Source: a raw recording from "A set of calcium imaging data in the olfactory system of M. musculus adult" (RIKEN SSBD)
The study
The authors use in vivo two-photon GCaMP imaging at several stages of the adult mouse olfactory system, comparing activity during nasal airflow (natural breathing, artificial sniffing or continuous flow) and during odors at several dilutions.

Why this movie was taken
It is one of a series of short scans of the dorsal bulb, recording ongoing activity in mitral/tufted cell dendrites in glomeruli of an anesthetized mouse. The indicator is GCaMP3 (brighter when calcium rises); the mouse line is not given. No odor is listed; the airflow condition is not stated and sniff times are unknown. Both panels show the same 509 x 509 µm field (1.99 µm per pixel). Left: fluorescence in gray. Right: dF/F, with black no change, red to yellow to white increases, and blue to cyan decreases. There are only 3 frames, 0.429 s apart, from 0.0 to 0.9 s, too slow to resolve sniffs; flicker or banding may be aliasing. The dF/F baseline is the mean of these same frames, with blur and no offset subtraction. Motion and bleaching are uncorrected.

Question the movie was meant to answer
Without a listed odor, does fluorescence in the mitral/tufted dendrites change over this short scan, and if so, where?

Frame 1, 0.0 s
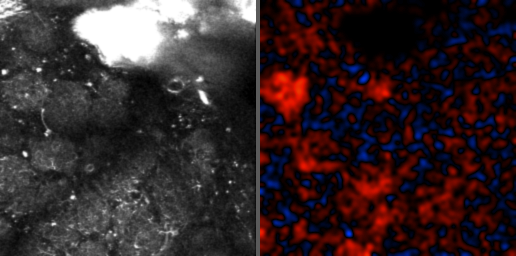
In the mouse olfactory bulb, sensory axons carrying the same odorant receptor converge on a glomerulus and release glutamate onto the apical tufts of mitral and tufted cells. Depolarization opens calcium channels (and NMDA receptors) in these dendrites, and GCaMP3 brightens as calcium rises. Periglomerular and short-axon cells regulate this input, and tufts sharing a glomerulus tend to be active together. Even without added odor, airflow can drive some glomeruli, because many olfactory sensory neurons are mechanosensitive; intrinsic bursting of the tufts can do so too. This scan asks whether such ongoing activity appears here.

The tufts form rounded, finely textured glomeruli, many about 80–100 µm across, separated by darker tissue with scattered bright processes and puncta. Calcium probably differs between glomeruli already. One is about 13% above its scan mean across most of its neuropil, and a patch about 40 µm wide is raised in a smaller rounded unit, while the large glomerulus between them sits at its mean. The dense, process-rich neuropil far from the saturated mass also holds connected rises of about 6–11%, too broad and coherent to be only speckle, although a glomerulus at its border is not raised. Because the baseline averages only these three frames, "raised" means higher now than later, so these tufts may be caught during or just after activity, though movement or bleaching could contribute. The saturated mass cannot report calcium.

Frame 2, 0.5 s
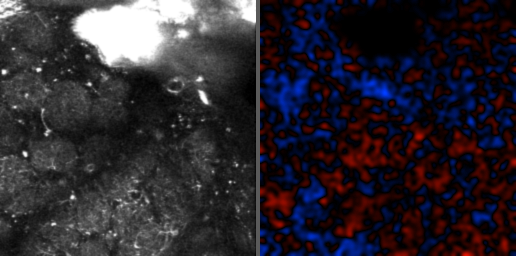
Calcium has probably fallen in the tufts that were raised at the start. The glomerulus that stood out across most of its neuropil has dimmed by about 16% and is now below its scan mean; the patch in the smaller unit has dropped about as far, while the large glomerulus between them has not changed. A patch at the edge of the dense neuropil also reverses. Elsewhere in that neuropil, and in a glomerulus beside it, fluorescence falls more modestly, by about 6–8%, bringing the raised areas back near their means. Because each drop covers connected neuropil, it fits tufts of one glomerulus quieting together better than pixel noise does. Calcium channels would close as the membrane repolarizes, and pumps and exchangers would clear calcium; GCaMP3 decay times of about 0.2 s in heart muscle cells [PMC4630588] suggest one frame interval is long enough for such dimming. Waning receptor input or periglomerular inhibition could end the activity; this movie cannot separate them.

A faint area between glomeruli now rises by several percent, and the large glomerulus holds steady, so the change is not uniform bleaching. The fine processes stay in register, which argues against sideways movement, but in such dim tissue a slight focus shift remains plausible. The below-mean values do not prove inhibition, since an early high in this three-frame baseline pushes later values down.

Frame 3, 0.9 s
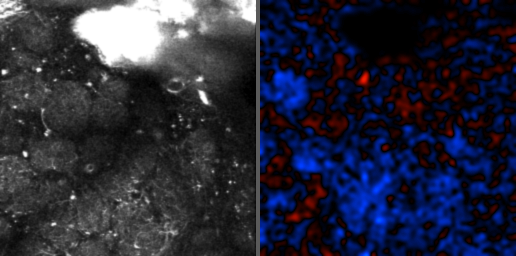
Calcium has probably fallen further in many tufts of the dense neuropil, which continues a decline rather than starting one. Three areas that were raised at the start, including the glomerulus beside the dense neuropil, lose another 7–9%, and tissue that had held steady or risen slightly at 0.5 s now falls with them. Shared loss of receptor input could lower several glomeruli together. The drop also crosses glomerular borders and dim tissue, so a small focus change or scattered light may contribute. Sideways movement is unlikely, because processes stay in register, and a general loss of illumination is too, because the large glomerulus and one bordering the dense neuropil stay near their means.

The glomerulus raised at the start remains low as a compact unit, consistent with its tufts staying quiet after early activity. The patch in the smaller unit regains only about a third of what it lost, and the patch at the edge of the dense neuropil regains less, so both remain below their starting level. Two compact structures instead brighten now: a star-shaped profile beside the smaller unit, by roughly 40% above its surroundings, and a punctum in a distant glomerulus whose neuropil is falling. These could be calcium rises in single juxtaglomerular cells or dendritic branches, though a slight focus shift could also brighten them. Three frames cannot separate ongoing bursts from undersampled breathing rhythm.

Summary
In each glomerulus, axons carrying one odorant receptor excite the apical tufts of a shared set of mitral and tufted cells. Depolarization admits calcium, GCaMP3 brightens, and clearance dims it again over a few tenths of a second; periglomerular inhibition can shorten the response.

At 0.0 s one glomerulus was about 13% above its scan mean across most of its neuropil, with rises in a patch of a smaller unit and in the dense neuropil far from the saturated mass; the large glomerulus between the first two was at its mean. By 0.5 s the first glomerulus had dimmed by about 16% and the small patch had reversed, while raised parts of the dense neuropil had fallen to near their means. At 0.9 s the first glomerulus was still low, the small patch had partly recovered, and the dense neuropil had fallen again, by 12–16% in all where it had been most clearly raised. The large glomerulus and one bordering the dense neuropil stayed nearly level. The glomeruli therefore did not change in step: the first dropped mainly in one interval, the dense neuropil across both.

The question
Yes for fluorescence, less surely for calcium. Fluorescence changes in the dendritic neuropil without a listed odor. The best evidence is the glomerulus that is high at 0.0 s and low at both 0.5 and 0.9 s: its change fills a glomerulus-sized unit, and its large neighbour does not share it. The dense neuropil's stepwise fall is also larger than the measurement scatter, but less specific, because it crosses borders and dim tissue. Level glomeruli and processes that stay in register argue against uniform bleaching, general dimming and sideways movement; a small focus change is not excluded. The three dF/F values at each point must average to about zero, so one high frame alone makes the other two look low, and inhibition cannot be inferred.

Longer scans of the series add two cautions. Fluorescence in all three averaged about 7–10% higher in the first half second than in the second half of the scan, so early highs may partly reflect the start of recording. Many regions also fluctuated at about 2.7–2.9 Hz, probably with breathing. That cycle is shorter than the 0.43 s between frames here, so this movie would alias it. One dye-loading study of anesthetized mice saw glomerular neuropil transients without odor only with deep breaths [PMC3578271]. Spontaneous bursting and airflow-driven input remain unseparated.

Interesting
1. Adjacent glomeruli differ: one drops by about 18% in all while its large neighbour changes by less than 1%. They may receive receptor types with different airflow sensitivity, since in other work airflow drove about half of glomeruli, by varying amounts [PMC13116878], or their tufts may burst independently. Confidence is high for the fluorescence difference, low for the cause. Longer, faster scans with recorded breathing, then naris occlusion and glutamate-receptor block, would test this.

2. At 0.9 s a star-shaped profile beside the smaller unit brightens by roughly 40% above its surroundings, and a punctum elsewhere brightens while its glomerulus dims. These could be calcium in single juxtaglomerular cells or tuft branches, out of step with the neuropil, or structures shifting through focus. Confidence is low. Sparse labelling, faster imaging and a calcium-independent red marker would distinguish them.

3. Bright rings persist in all frames, one near the saturated mass, about 25 µm across, and a smaller one between glomeruli, about 12 µm across, both measured along the brightest part of the rim. The smaller could be a juxtaglomerular cell body with an indicator-free nucleus; the larger could be labelled processes around a vessel or an unhealthy cell. Confidence is low. A z-stack with vascular dye and nuclear stain would identify them.

